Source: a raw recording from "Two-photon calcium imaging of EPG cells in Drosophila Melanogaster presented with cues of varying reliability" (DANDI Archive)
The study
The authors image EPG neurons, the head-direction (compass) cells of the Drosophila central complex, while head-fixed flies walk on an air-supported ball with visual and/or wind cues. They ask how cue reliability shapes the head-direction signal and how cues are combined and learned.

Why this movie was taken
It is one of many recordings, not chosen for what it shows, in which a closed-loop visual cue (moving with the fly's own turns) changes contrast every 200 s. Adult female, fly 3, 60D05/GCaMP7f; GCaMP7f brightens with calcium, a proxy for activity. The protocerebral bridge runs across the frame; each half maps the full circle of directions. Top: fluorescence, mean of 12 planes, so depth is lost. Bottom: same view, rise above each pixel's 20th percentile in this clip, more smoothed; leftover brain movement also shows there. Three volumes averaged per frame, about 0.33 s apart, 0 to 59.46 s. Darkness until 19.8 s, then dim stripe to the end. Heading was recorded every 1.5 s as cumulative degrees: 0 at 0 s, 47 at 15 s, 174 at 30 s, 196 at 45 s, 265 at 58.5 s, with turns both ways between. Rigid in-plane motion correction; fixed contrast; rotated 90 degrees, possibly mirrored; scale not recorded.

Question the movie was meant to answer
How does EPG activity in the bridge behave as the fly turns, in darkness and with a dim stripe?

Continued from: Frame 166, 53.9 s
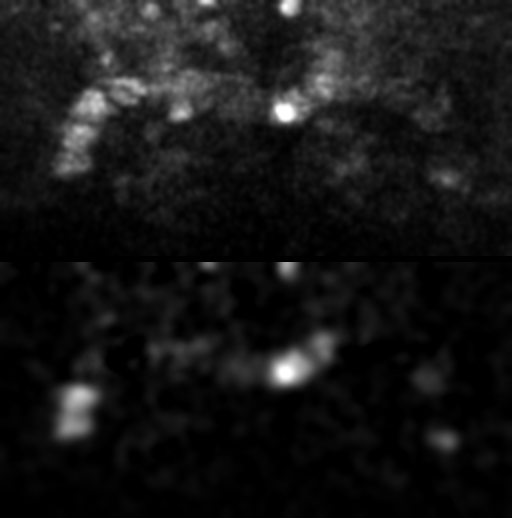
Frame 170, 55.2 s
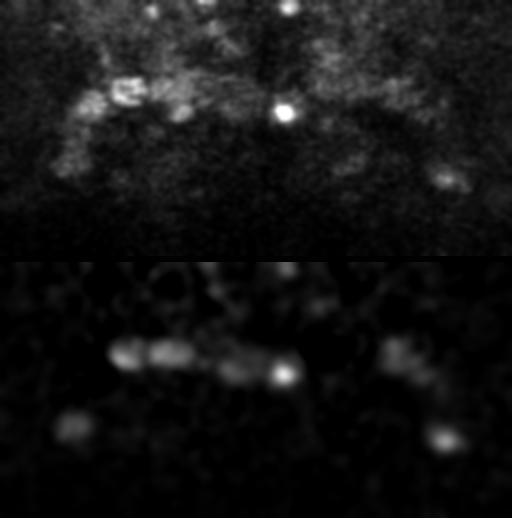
The EPG bump leaves the tip position outward through the wrapped edge of its map, and activity is re-forming on the far side. It holds near the edge until 54.2 s, then by 54.6 s the first arm's second glomerulus from the tip goes dark, leaving only the tip, while the opposite far-lateral spot and the first half's medial glomeruli strengthen. At 54.9 s GCaMP7f spreads along those medial glomeruli. By 55.2 s the inner pair and the opposite lateral glomeruli light up as the tip and midline glomeruli dim.

This graded order, with the third glomerulus dark throughout, argues against an inward slide and against a simple switch between two sites. The bump centre moves about 85 degrees from its 53.9 s place, retracing the last sweep; the tip, midline and far-lateral signals left behind are probably decaying calcium, so its leading edge looks further ahead. A fast PEN-driven turn is likely. Heading falls from 226 degrees at 54.0 s to 200 at 55.5 s, so a turn back did occur, but it is smaller than the bump's swing, and earlier falls went with inward motion.

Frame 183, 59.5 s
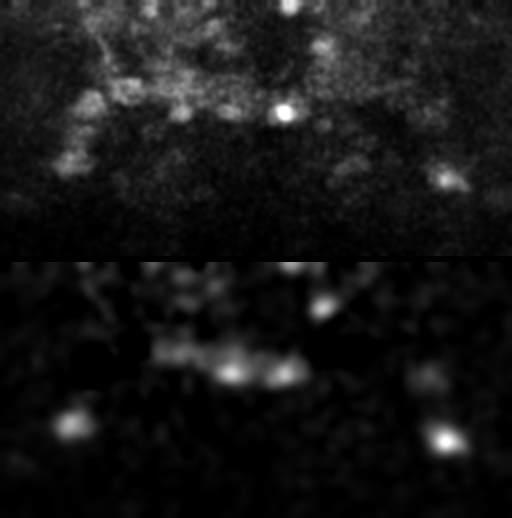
The EPG bump keeps swinging widely, ending with a clear outward sweep through the wrapped edge of its map. By 55.9 s activity spans the first arm from its inner pair to the tip, then by 56.5 s the tip pair and midline group dominate. At 56.8 s the inner pair lights with the medial, midline and far-lateral glomeruli while the second and third glomeruli stay low, so the return to a compact inner bump by 57.2 to 57.5 s was probably outward through the wrap. At 58.2 s the arm's third glomerulus and tip light together, and by 58.8 s GCaMP7f has moved to the medial, midline and far-lateral glomeruli, five or more glomeruli outward, well over half a circle, in about 1 s. The tip then brightens again by 59.5 s, so the bump broadens or steps back slightly.

Because the third glomerulus is recruited as the inner pair fades, a PEN-driven turn explains this sweep better than site competition. Heading rises from 206 degrees at 57.0 s to 265 at 58.5 s, so a turn did occur, but the bump covered several times that angle. The estimate therefore overshot or slipped, or fast turns went unsampled; stripe anchoring is not shown.

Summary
EPG neurons hold the fly's heading estimate as a bump of activity on a ring, read here as one matched group of active glomeruli in each half of the bridge. Recurrent excitation and broad inhibition are known to keep it compact; PEN neurons shift it, and visual ring neurons tie it to landmarks.

In darkness the bump was already present and mobile: it moved out and back by 3.3 s, nearly faded at 6.5 s, swung both ways and jumped inward at about 8.5 s, then moved over two to three glomeruli until about 16 s. From 16.7 to 18.9 s it went about three glomeruli outward. It broadened and briefly split at 19.3 s, before the dim stripe appeared. With the stripe it kept swinging, held still from 22.2 to 23.5 s, then jumped outward by 24.2 s. It reached the wrapped edge near 27 s, returned by 31 s, ranged widely while dim until about 35 s and stayed relatively stable until 44.4 s. From 45 s it moved repeatedly between the inner glomeruli and the wrapped edge, ending at the edge. The positions read separately from the two halves agreed to about 12 degrees when the bump was clear.

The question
Largely answered for the first half of the clip. EPG activity forms paired groups that move together and wrap around the map, in darkness and with the stripe. The bump also followed turning. When recorded heading rose, the bump moved outward in the first arm, and when heading fell it moved inward. Over 1.5 s steps the two changes correlate at -0.84 in darkness and -0.87 from 19.5 to 31.5 s; the same comparison finds clear tracking in two other flies. The bump moved about 1.3 to 1.7 times as far as the fly. The offset between bump and heading jumped inward by roughly 90 degrees at 8.5 s, then stayed roughly constant from 9 to 31.5 s, through stripe onset. Tracking in darkness with occasional shifts in offset is known from other work (PMC5440168, PMC12724720).

Tracking then degraded. The offset changed between 31.5 and 35 s, while the bump was dim. It was fairly steady from 35 to 44 s, when the fly turned little. After 45 s the bump swung further than recorded heading, often in the opposite sense to before. The dim stripe therefore did not visibly reset or stabilize the bump, and bump strength did not rise with it. Heading samples 1.5 s apart cannot exclude fast turns between them, and one fly in one clip cannot measure the stripe's effect.

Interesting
1. The relation between bump and heading changes within one stripe period, from steady before 31.5 s to overshooting and apparently reversed after 45 s. The bump may be slipping, or whole fast turns may be hidden between samples. Confidence that the relation changed is moderate; confidence in the cause is low. Heading sampled at the imaging rate would decide.

2. Activity sometimes passes between distant sites with both lit (19.3, 46.4, 48.0 s). Several of these passages run through the medial glomeruli and the wrap (48.7, 53.3, 54.9 s), so rotation explains them better than a switch. Competition between two candidate headings under weak inhibition, or slow calcium decay, may still contribute. Confidence is low to moderate. Faster imaging and Delta7 silencing would separate these.

3. Two off-bridge spots are tuned. Bump position accounts for about 60 percent of the variation in the midline spot at the top edge, which prefers the wrapped edge, and about a third of that in another spot above the opposite half's near-midline glomeruli. They may be EPG neurites or cell bodies. Confidence is moderate; tracing single cells would test it.

4. A weak bump tends to be followed by larger shifts: the median later move over 0.65 s is about 49 degrees when the bump is weak and 27 when it is strong. In other work a reduced bump was suggested to destabilize the compass (PMC5440168). Position is also measured less precisely in a weak bump, so confidence is low; relate amplitude to later displacement, controlling for walking speed and measurement noise.

